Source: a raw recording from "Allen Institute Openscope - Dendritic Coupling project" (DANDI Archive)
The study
The authors image layer 2/3 or layer 5 pyramidal neurons in visual cortex of awake mice at two depths at once, to ask whether coupling between apical dendrites and cell bodies depends on how well visual input matches predictions. Mice are habituated to Gabor sequences and natural movies, whose patterns are violated in later sessions.

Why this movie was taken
It is one of many recordings, not chosen for what it shows; its sequences contain no violations. Female mouse 647715 (Rbp4-Cre;Camk2a-tTA;Ai93, 152 days old), head-fixed on a running wheel, primary visual cortex. Two-photon GCaMP6f (grey, brighter when calcium rises) in layer 5 pyramidal neurons. Left: nominal depth 6 µm, aimed at apical dendrites. Right: 330 µm, aimed at cell bodies. Bright cells can ghost between panels. Blank screen 0-9.8 s, then Gabor sequences to 50.1 s (four 0.3 s images and 0.3 s blank, every 1.5 s). Mean running speed per 2.5 s is 0-3 cm/s. Motion-corrected and denoised by the authors; 3 raw frames averaged, about 0.31 s per frame, so faster changes are blurred. Contrast is fixed, over a narrow range set separately for each panel. Scale not recorded; orientation may be rotated or mirrored.

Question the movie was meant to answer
Does fluorescence in either plane change over the clip, where and when, and is any change related to the Gabor sequences, to running or to the other plane?

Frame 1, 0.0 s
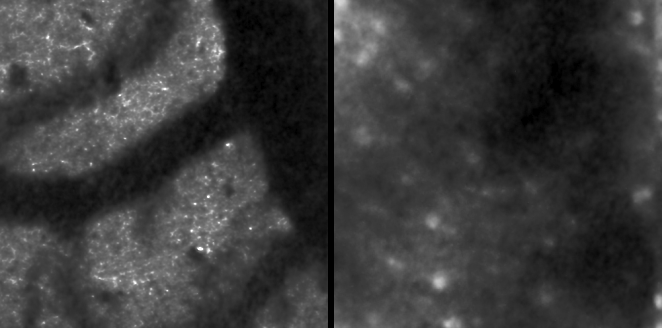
These layer 5 pyramidal neurons span the cortex: each cell body sends an apical dendrite to a tuft just beneath the pia. Feedback from higher areas reaches the tuft, while much of the feedforward drive arrives nearer the soma. Other work shows that dendritic calcium spikes can couple tuft to soma, and that back-propagating action potentials carry signals the other way. GCaMP6f reports the resulting calcium rises, with decay over hundreds of milliseconds. The experiment asks whether familiar, predictable Gabor sequences engage the two compartments together.

At present the screen is blank, so any activity is spontaneous or tied to the animal's state. In the superficial plane, labelled tufts form a dense mesh of bright puncta and short branches, probably dendrites cut in cross-section or running within the plane. Broad dark bands dividing it are probably pial vessels, which contain no indicator. In the deep plane, a few blurred, soma-sized spots stand out from diffuse neuropil; some could be thick apical trunks. Its darker upper region lies roughly beneath the superficial dark zone, so vessels overhead may be shadowing it.

One frame cannot separate active cells from strongly expressing ones, so this serves as the baseline.

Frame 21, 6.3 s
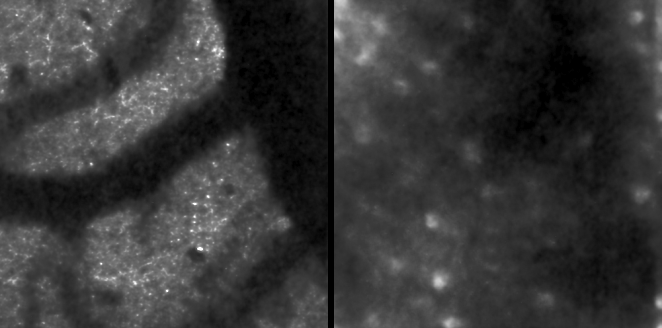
With the screen still blank, the clearest calcium event is in the tufts: one short dendritic segment near the lower vessels flashes at 3.5 s and is nearly back to baseline by 4.1 s. So brief and local a signal, in one frame's rise, fits a dendritic calcium event or a burst of clustered synaptic input. It does not spread through the tuft mesh, and no deep cell visibly rises with it, although its own soma may lie outside the imaged plane.

The deep layer 5 network shows no comparably abrupt somatic transient. Two faint soma-sized profiles, one near the middle of the deep plane and one above it toward the bright cluster, stand out progressively from about 3 s and persist, while the brightest cells barely change. Modest spontaneous firing could lift them, but a small axial shift of the tissue is at least as likely, because the rise is gradual and sustained and the profiles change shape as well as brightness.

Diffuse neuropil also dims slowly. The vessel lumens, which contain no indicator, dim with it, so this is mainly a change in shared background rather than falling neuropil calcium. Nothing here gives a clear sign of tuft–soma coupling.

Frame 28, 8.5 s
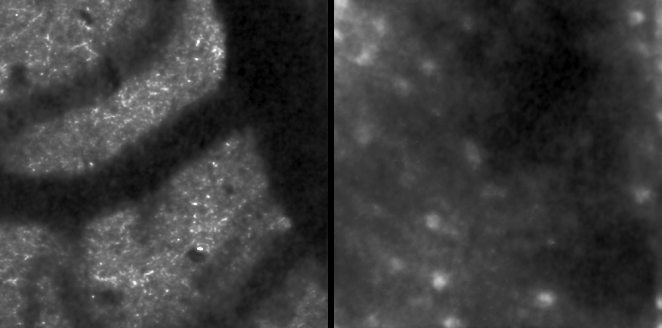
One layer 5 neuron near the lower edge of the deep plane has probably just fired a short burst of action potentials, opening voltage-gated calcium channels. Its soma-sized profile stays faint until about 7.9 s, lifts slightly at 8.2 s, then brightens sharply by 8.5 s. This is the first deep-plane change with the abrupt onset expected of a GCaMP6f transient. Its bright neighbours hold steady and nothing changes shape around it, so tissue movement is a poorer explanation here than for the earlier slow drift. The profile could still be a thick apical trunk rather than a cell body.

The screen is blank until 9.8 s, so the Gabor sequences cannot have caused this event; spontaneous network input is likely. In the superficial plane, one short tuft branch brightens in the same two frames as the cell, a little at 8.2 s and sharply at 8.5 s. It lies next to, but is distinct from, the segment that flashed at 3.5 s, and away from the cell's own position, so optical crosstalk between planes is unlikely. A burst reaching this cell's own tuft would look like this, but one untraced coincidence leaves shared input equally possible.

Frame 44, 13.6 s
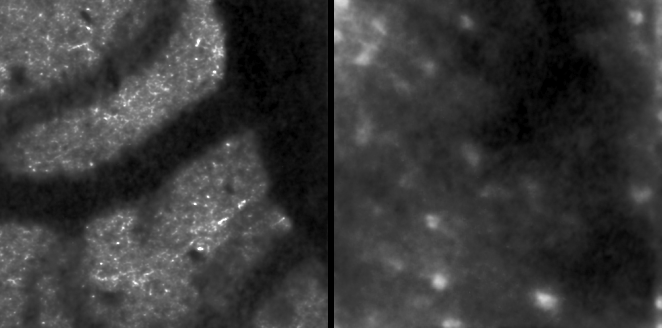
Several layer 5 neurons now fire separate calcium transients, with no sign of a synchronized population response. The lower-edge cell's signal falls by about 9.5 s, strengthening the case for a spontaneous burst. After the Gabors start at 9.8 s, it climbs by 11.0-11.3 s, peaks again around 12.3 s and falls by 13.6 s, probably reflecting repeated spiking that outpaces calcium clearance. The branch that flashed with its first burst rises modestly with both peaks. A cell at the upper edge flares at 10.4 s, one cut by the lower side edge at 10.7-11.0 s, and one near the top at 12.6 s. A tuft segment between the upper and broad vessels is active at 10.7-11.0 s, with the side-edge cell.

These flares fall within the first sequence or around the end of the second, but none visibly repeats, so visual drive is possible but unproven. The strongest tuft event is in an oblique dendrite below the broad vessel. Two of its segments jump at 12.9 s, just after the third sequence begins (due at about 12.8 s), peak at 13.2 s and have half faded by 13.6 s. A segment across the vessel follows the same course, suggesting one branching tuft or shared input. No deep cell rises with them, though their soma may lie out of view.

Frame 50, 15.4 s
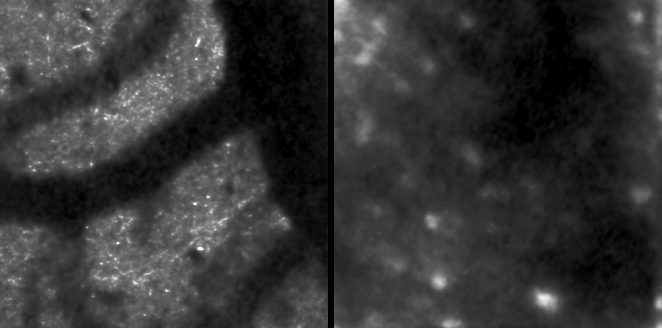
The lower-edge layer 5 cell fires again before its previous calcium load has cleared. Its signal, still elevated at 13.9 s, jumps at 14.2 s, peaks at 14.5 s and decays through 15.4 s, as expected for a brief spike burst followed by calcium extrusion and indicator unbinding. Its deep neighbours hold steady. The rise coincides with the start of the fourth Gabor sequence (due at about 14.3 s), whereas its previous peak came within a sequence and its first burst preceded all stimuli, so recurrent spontaneous firing still explains it at least as well as visual drive.

In the tufts, the oblique dendrite dims while this cell rises, making it a weak candidate for that cell's own branch. The short branch that flashed with this cell's first burst is a better one: it brightens strongly at 14.2-14.5 s and fades by 14.8 s, and a second segment farther along the same territory rises with it. The branch reaches its peak one frame before the cell, but thin dendrites fill and clear quickly, so at 0.31 s per frame their order is unresolved. A back-propagating burst or a dendritic spike could link them. Repetition makes chance less likely, although the structures remain untraced and common input could drive both.

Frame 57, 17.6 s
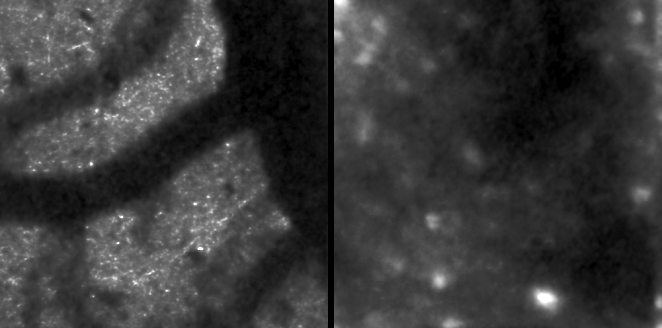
The lower-edge layer 5 cell fires yet another burst, its strongest signal in this interval. Its calcium declines until about 16.7 s, then jumps at 17.3 s and is still higher at 17.6 s, so spikes are probably still adding calcium faster than it is cleared. The last rise coincides with the start of the sixth Gabor sequence (due at about 17.3 s), but the cell kept decaying through the fifth and its bursting began on the blank screen. Intrinsic or network-driven bursting is probably a better explanation than a response to every sequence.

A cell at the deep plane's corner, beside the bright cluster, flares separately at 16.1-16.4 s, during the fifth sequence, then fades; a large cell below the cluster had given a weak transient at 15.8 s. In the tufts, the same short branch that accompanied the bursts at 8.5 and 14.2 s flashes at 17.3 s and is dim by 17.6 s. It has now risen with this cell on every clear burst, and not between them. That is what coupling through a shared apical dendrite would produce, whether by back-propagating spikes or by a tuft event that triggers the burst, though common input to two cells remains possible without a traced connection.

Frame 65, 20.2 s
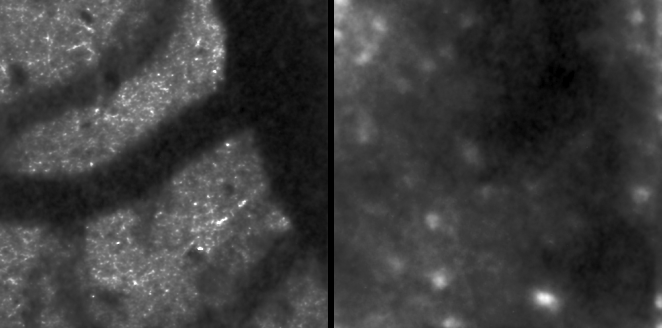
The lower-edge layer 5 cell probably fires again before clearing its last burst. Its calcium stays high at 18.0 s, falls by 18.6-18.9 s, climbs from 19.2 s to a second peak at 19.5 s, then drops by 20.2 s, while its neighbours hold steady. The new rise comes only about 2 s after the last one, so irregular bursting fits better than a fixed rhythm. It falls within the seventh Gabor sequence (due at about 18.8 s), but the cell was decaying through much of the sixth, so locking to the stimulus remains unconvincing. The short tuft branch that goes with this cell rises again at 19.5 s, more weakly than at 17.3 s, so the pairing holds but its strength varies.

The oblique dendrite below the broad vessel brightens at 20.2 s in separate short segments, when the cell is already fading. This frame spans the start of the eighth sequence (due at about 20.3 s), and the dendrite's earlier flare followed the start of the third by about 0.1 s, so an onset-linked response becomes worth watching. Clustered synaptic input or a dendritic spike could carry it. The mismatch argues against this dendrite belonging to the lower-edge cell; its own soma may lie outside the plane.

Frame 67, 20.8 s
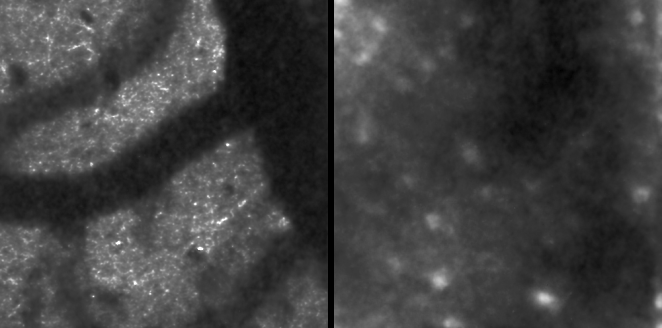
The lower-edge layer 5 cell is now mainly clearing calcium. Its signal falls steadily from 20.2 to 20.8 s with its outline in place, as expected when spiking slows or stops, pumps and exchangers remove calcium, and GCaMP6f releases it. The eighth Gabor sequence should have begun near 20.3 s, yet the cell shows no new rise, so the early part of this sequence does not visibly drive it. Its neighbours stay steady; one has a ring-like profile with a darker centre, probably a soma whose nucleus excludes the indicator.

In the tufts, the oblique dendrite is brightest at 20.5 s, just after the sequence starts, and dims by 20.8 s while images continue. This favours a brief calcium event at sequence onset over sustained drive or a focus change, as nearby puncta hold steady. Both compartments now decay together, but the dendrite rose while the cell was falling, so the shared decay is no evidence of coupling. Elsewhere in the same tuft territory, one punctum brightens at 20.8 s, possibly local synaptic input, with no matching somatic rise.

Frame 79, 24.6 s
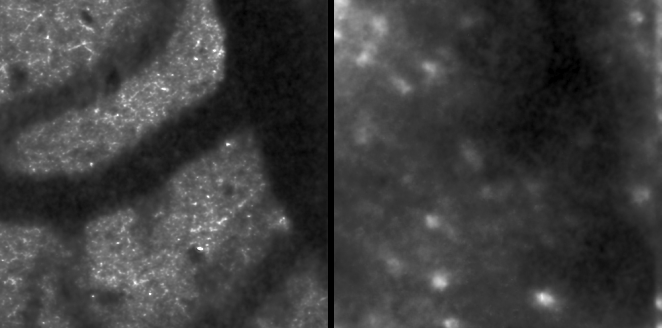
The lower-edge layer 5 cell fires another strong burst after its longest recent decline. Its calcium falls from 20.8 to 22.7 s through the rest of the eighth Gabor sequence and into the ninth (due at about 21.8 s), jumps by 23.3 s, stays high at 24.0 s and is still clearly elevated at 24.6 s. The rise falls at the start of the tenth sequence (due at about 23.3 s), but the skipped sequences still favour irregular bursting. Its usual partner branch rises only weakly, at 23.6 s, so a strong somatic burst need not produce a strong tuft signal.

The oblique dendrite follows a different schedule: two segments flash at 21.7-22.1 s, as the ninth sequence begins, and again at 23.3-23.6 s, as the tenth begins. With the flare at 20.2-20.5 s, it has now responded at the start of three consecutive sequences, each time for only a few hundred milliseconds. Input tied to sequence onset is therefore a likelier driver than chance local activity, and its overlap with the somatic burst at 23.3 s is probably incidental.

Below the deep plane's bright cluster, one soma-sized profile strengthens slightly from about 22 s and a neighbour flares at 24.6 s. Deep background dims and a mid-plane profile sharpens, so a slow axial shift may contribute.

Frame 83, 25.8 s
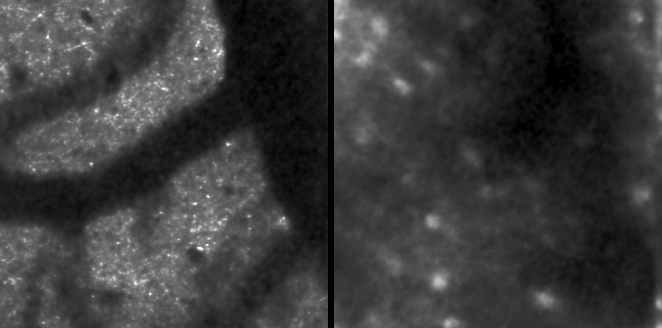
A second layer 5 neuron, just below the bright cluster, probably fires a brief spike burst. Its profile jumps between 24.6 and 24.9 s, stays high at 25.2 s and decays through 25.8 s. A thin process pointing toward the cluster lights up with it, most likely its own dendrite sharing the calcium entry. It and several neighbours are elongated along a similar axis, so some of these profiles could be apical trunks cut obliquely rather than cell bodies.

The onset falls near the start of the eleventh Gabor sequence (due at about 24.8 s), so visual drive is possible, but one coincidence does not show it. Its neighbour fades after 24.6 s, so the two are not synchronized, and real firing looks likelier than an axial shift. The lower-edge cell continues to clear calcium. The oblique dendrite, which had flared at the start of the previous three sequences, stays quiet at this one, so its apparent onset response is not obligatory. The tufts show no clear match for the new somatic burst.

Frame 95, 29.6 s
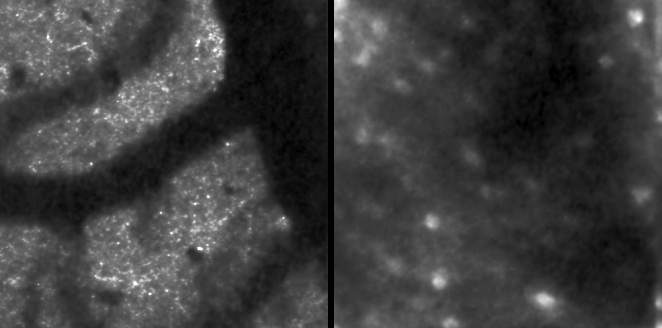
Layer 5 neurons take turns firing over these four seconds, without a shared population burst. One previously steady neighbour of the lower-edge cell brightens at 27.1 s and has partly decayed by 27.7 s; its high baseline therefore did not preclude a brief transient. The corner cell beside the bright cluster also flares at 27.1-27.7 s, while the cell at the opposite upper edge, active early in the first sequence, is brightest again at 28.4 s and dims through 29.6 s. The cell below the cluster continues clearing calcium.

The lower-edge cell declines until 29.0 s, then jumps by 29.6 s, probably a new spike burst after roughly six seconds without an obvious one. That rise falls near the start of the fourteenth Gabor sequence (due at about 29.3 s), but the cell stayed quiet through the previous three, again favouring irregular firing over reliable visual drive.

In the tufts, the branch that accompanied its earlier bursts rises only slightly at 29.6 s. Back-propagating spikes from a weaker burst could fade before reaching the tuft: in other recordings from V1, about 40% of somatic layer 5 events were lost on the way (PMC6974354). Other short branches near the lower vessel also begin to brighten at 29.6 s. No widespread tuft response accompanies the somatic events.

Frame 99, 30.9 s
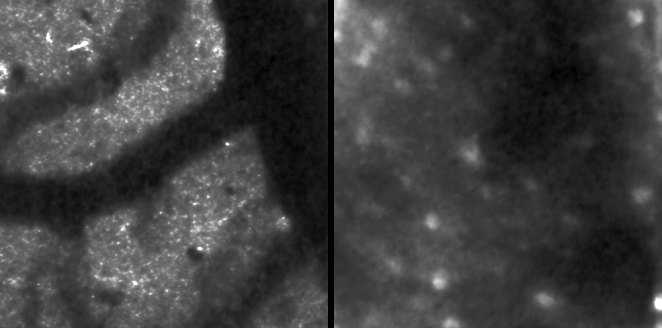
The layer 5 neuron cut off by the deep plane's side edge, which flared at 11.0 s, fires again. It is near baseline at 29.6-29.9 s, reaches the display limit by 30.3 s and is still there at 30.9 s, so clipping may hide its peak. Meanwhile the lower-edge cell clears its own calcium. The branches by the lower vessel peak at 29.9 s together with a small deep profile below the upper-edge cell, and both fade by 30.6 s.

In the tuft territory beyond the upper vessel, an oblique branch brightens abruptly at 30.6 s and strengthens at 30.9 s, joined by a nearby short process and a patch of puncta. Such grouped recruitment suggests a dendritic event shared across branches of one cell, or common input to several. The mid-plane profile follows it frame by frame, rising at 30.6 s and brighter still at 30.9 s, so this profile is probably a soma or trunk that fires and is the better deep match. The edge cell began one frame earlier, and its burst at 11.0 s had no such tuft event, which makes it a weaker one. The grouped event starts around the blank that closes the fourteenth Gabor sequence; nothing suggests visual drive.

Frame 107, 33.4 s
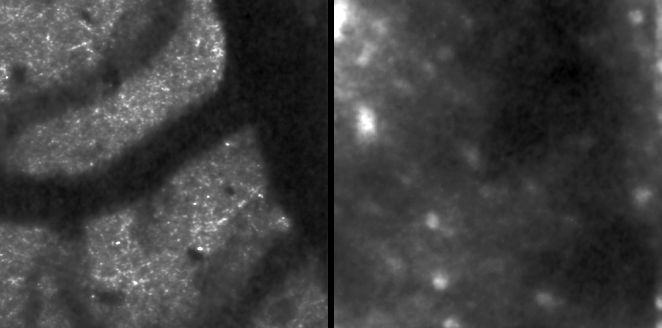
A large layer 5 neuron below the bright cluster now fires a strong burst, adding calcium faster than it can clear it: faint through 32.5 s, it rises by 33.1 s and nears the display limit at 33.4 s. The corner cell is also active, very bright by 31.8 s and still high, and a small cell near the bright cluster fires briefly at 31.2-31.5 s. The large cell's burst begins within the sixteenth Gabor sequence (due at about 32.3 s), but it stayed faint through the fifteenth.

The branches beyond the upper vessel have already lost much of their signal by 31.2 s and are near baseline by 31.8 s, and the mid-plane profile dims over the same frames. A fall this quick favours firing over slow drift for that profile, and rising and falling together makes the pair a plausible case of soma–tuft coupling, though seen once and untraced. The side-edge cell decays more slowly, still clearly elevated at 31.8 s.

The oblique dendrite below the broad vessel flashes in two segments from 32.2 s, peaking at 32.5 s, again as a sequence begins. Like its earlier flares it lasts a few hundred milliseconds and precedes the new somatic burst, so input tied to sequence onset is the likelier driver.

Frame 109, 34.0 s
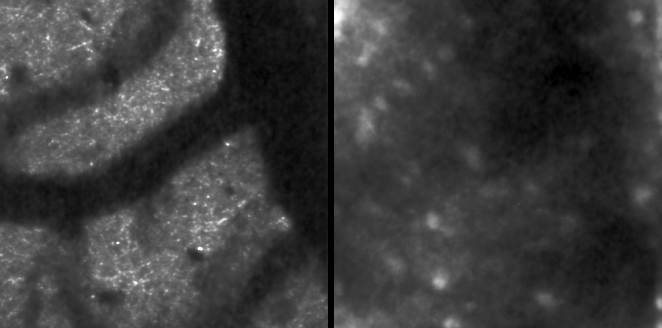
The large layer 5 neuron below the bright cluster has stopped its strong burst and is now clearing calcium. Its signal is highest at 33.4 s, drops sharply by 33.7 s and is a modest residue at 34.0 s, with its outline in place. A loss this fast fits GCaMP6f decay after spiking ends abruptly, and is hard to explain by slow axial drift. It begins around the blank that closes the sixteenth Gabor sequence, and the start of the seventeenth (due at about 33.8 s) brings no visible new rise.

A small profile beside this neuron is barely detectable at 33.7 s but clear at 34.0 s. Because it rises while the large cell falls, it is probably a separate cell or trunk rather than a process sharing that burst, though one frame makes this tentative.

In the tufts, the oblique dendrite below the broad vessel dims gradually in parts. No widespread tuft event accompanied this strong somatic burst, although the cell's own tuft may lie out of view.

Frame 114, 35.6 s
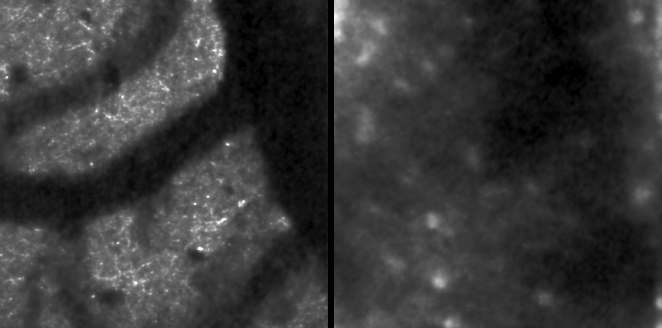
The tufts host the clearest new event, while the deep layer 5 cells mostly return toward baseline. The oblique dendrite below the broad vessel, still modestly bright from before, flares again in separate segments at 35.3 s and stays bright at 35.6 s. The rise coincides with the start of the eighteenth Gabor sequence (due at about 35.3 s). Its flares at the third, eighth, ninth, tenth and sixteenth sequences also came within about 0.4 s of onset, so coincidence is becoming an unlikely explanation, although it skips most sequences. A short branch in the same tuft territory flashes at 35.3 s and is dim by 35.6 s; the same segment flashed at 3.5 s on the blank screen, so this branch at least does not need the stimulus.

No visible deep cell rises with either. That need not mean local dendritic drive: in other V1 recordings almost all tuft transients had a counterpart nearer the soma (PMC6974354), so the parent cells may simply lie outside the imaged plane.

In the deep plane, the large cell's residue fades further. Diffuse neuropil dims slowly, but so do the indicator-free vessel lumens, so this is mostly shared background. The small profile clear at 34.0 s is gone by 34.4 s, so my suggestion of a separate active cell rests on a single frame.

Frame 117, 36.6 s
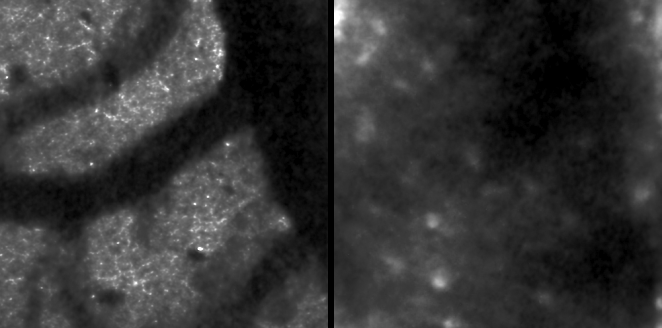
The corner cell beside the bright cluster fires again while the oblique tuft dendrite falls silent. The corner cell, which had been declining since 33.4 s, climbs from 35.9 s to another bright level by 36.6 s, late in the eighteenth Gabor sequence (due at about 35.3-36.5 s). Its earlier flares fell at other points in the sequence cycle, so this timing does not indicate visual drive.

The oblique dendrite below the broad vessel loses its bright segments between 35.6 and 35.9 s, leaving a faint continuous line. Thin dendrites clear calcium quickly because they have much membrane for little volume, and nearby bright puncta hold steady, so the end of a brief event is likelier than a focus shift. The dendrite falls silent while images continue, which fits a response to the onset of the sequence rather than to every image. The corner cell rises as the dendrite fades, so the two are not simply coupled.

A profile near the lower edge, the recurrent burster, fades further from 35.6 to 36.6 s without visibly responding to this sequence, and its neighbours barely change. Diffuse deep background continues its slow dimming together with the vessel lumens, so it says little about neuropil activity.

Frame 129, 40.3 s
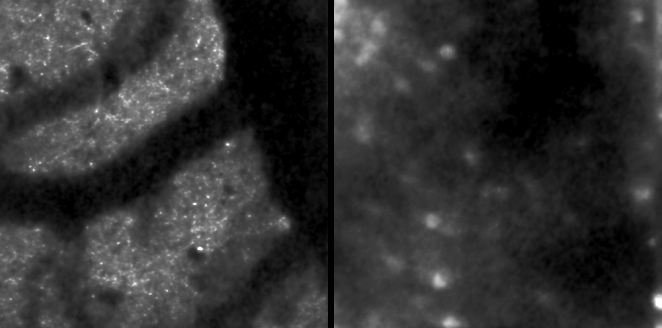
A layer 5 neuron beside the deep plane's side edge fires briefly while two tuft segments are also active. Between the upper and broad vessels, two separate dendritic segments brighten by 37.2 s, peak at 37.5 s and are fading at 37.8 s; the deep profile is unchanged at 37.2 s, rises at 37.5 s and peaks at 37.8 s, and all three are near baseline by 38.4 s. Neighbours hold steady, so movement is unlikely. The tuft's one-frame lead would suit dendritic drive preceding somatic spiking, but indicator in thin dendrites also responds faster than in a soma, the structures are untraced, and shared input is equally possible. The corner cell has another peak at 37.5 s, then declines.

By 40.3 s a small cell near the bright cluster, which also fired at 31.5 s, lights up, and the cell clipped by the lower side edge brightens strongly, as it did at 11.0 and 30.3 s. No comparable tuft event accompanies them, and the branches beyond the upper vessel stay quiet, which confirms that they are not regular partners of the side-edge cell. These events fall within the nineteenth and twenty-first Gabor sequences (due at about 36.8 and 39.8 s), but the twentieth evokes no clear counterpart, so reliable visual drive of these cells remains unsupported.

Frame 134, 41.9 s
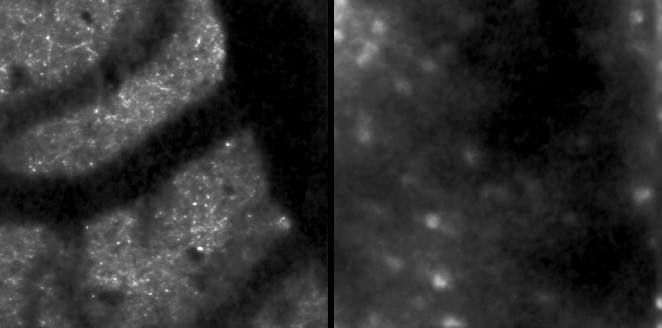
The layer 5 neurons that just fired are now clearing calcium, each at its own pace. The cell near the bright cluster has almost faded by 41.0 s, whereas the cell clipped by the lower side edge stays very bright through 40.7 s and then declines to a residue at 41.9 s, as expected if it fired a larger or longer burst.

A small profile above the clipped cell, already faintly lit at 40.3 s, peaks at 40.7 s and is largely gone by 41.3 s. Its steady, brighter neighbour argues against movement, so this is probably a brief calcium event in a small trunk or the edge of a soma. All three decay across the end of the twenty-first Gabor sequence and the following blank, and the twenty-second (due at about 41.3 s) brings no visible new burst by 41.9 s.

In the tufts, a short branched process beyond the upper vessel is visible at its resting brightness but does not flare with the side-edge cell's burst, unlike its strong event at 30.6-30.9 s, and the oblique dendrite below the broad vessel is quiet. This interval therefore gives no support for coupling between the side-edge cell and those branches.

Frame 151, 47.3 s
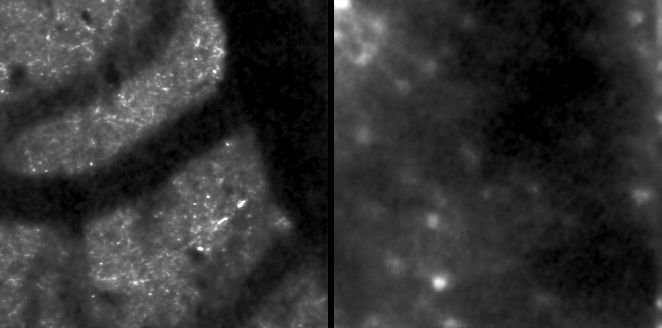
A steadily bright layer 5 neuron near the lower edge fires a strong burst, then clears the calcium while its neighbours stay quiet. It jumps from baseline at 43.8 s to the display limit by 44.1 s, holds there until about 45.1 s, probably with continued spiking, and decays through 47.3 s. The twenty-fourth Gabor sequence was due at about 44.3 s, but the twenty-third evoked no such burst.

In the tufts, the oblique dendrite below the broad vessel flares after about ten quiet seconds. Two segments jump at 45.7 s, as the twenty-fifth sequence begins (due at about 45.8 s), dim by 46.6 s, then jump again at 47.3 s, as the twenty-sixth begins (due at about 47.3 s). A segment across the vessel rises with the first flare. This repeats the earlier pattern of brief flares at the start of successive sequences, separated by long silences, as if input tied to sequence onset reached the dendrite only in some states.

The corner cell beside the bright cluster flares at 46.3-46.6 s, between these two dendritic events, and stays fairly bright. It rises as the dendrite dims, so it does not match it. A thin process beside a steady deep profile fades while the mid-plane profile elongates, perhaps from slow axial drift.

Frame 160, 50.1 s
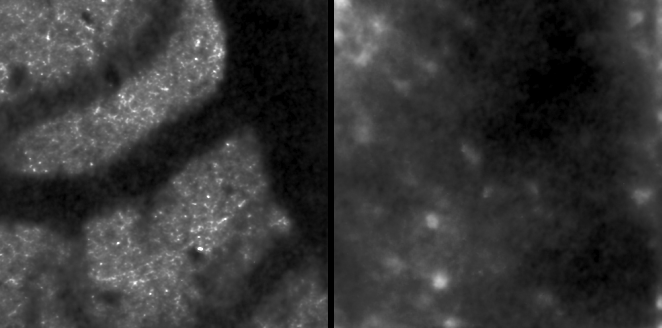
The oblique dendrite below the broad vessel fires for a third successive sequence while the deep layer 5 cells mostly stay quiet or clear calcium. Its two segments fade from 47.3 to 48.2 s, jump at 48.9 s, just as the twenty-seventh Gabor sequence begins (due at about 48.8 s), and are dim again by 50.1 s. A segment across the broad vessel brightens with them. Nearby puncta hold steady, so renewed calcium entry is likelier than a focus shift. Flares have now come at the start of the twenty-fifth, twenty-sixth and twenty-seventh sequences, as they did at the eighth to tenth, which makes an onset-linked input the best explanation, although most sequences still evoke nothing.

No clearly resolved deep cell fires with this flare; one dim, clipped profile at the bottom edge rises slightly, too weakly to identify as a partner. The corner cell eases down by 50.1 s. The lower-edge neuron that burst at 44.1 s declines slowly toward its high baseline, reaching it only near 49.5 s. That is slow for GCaMP6f decay alone, so further spiking probably prolonged it. The mid-plane profile sharpens gradually, as slow axial drift would produce.

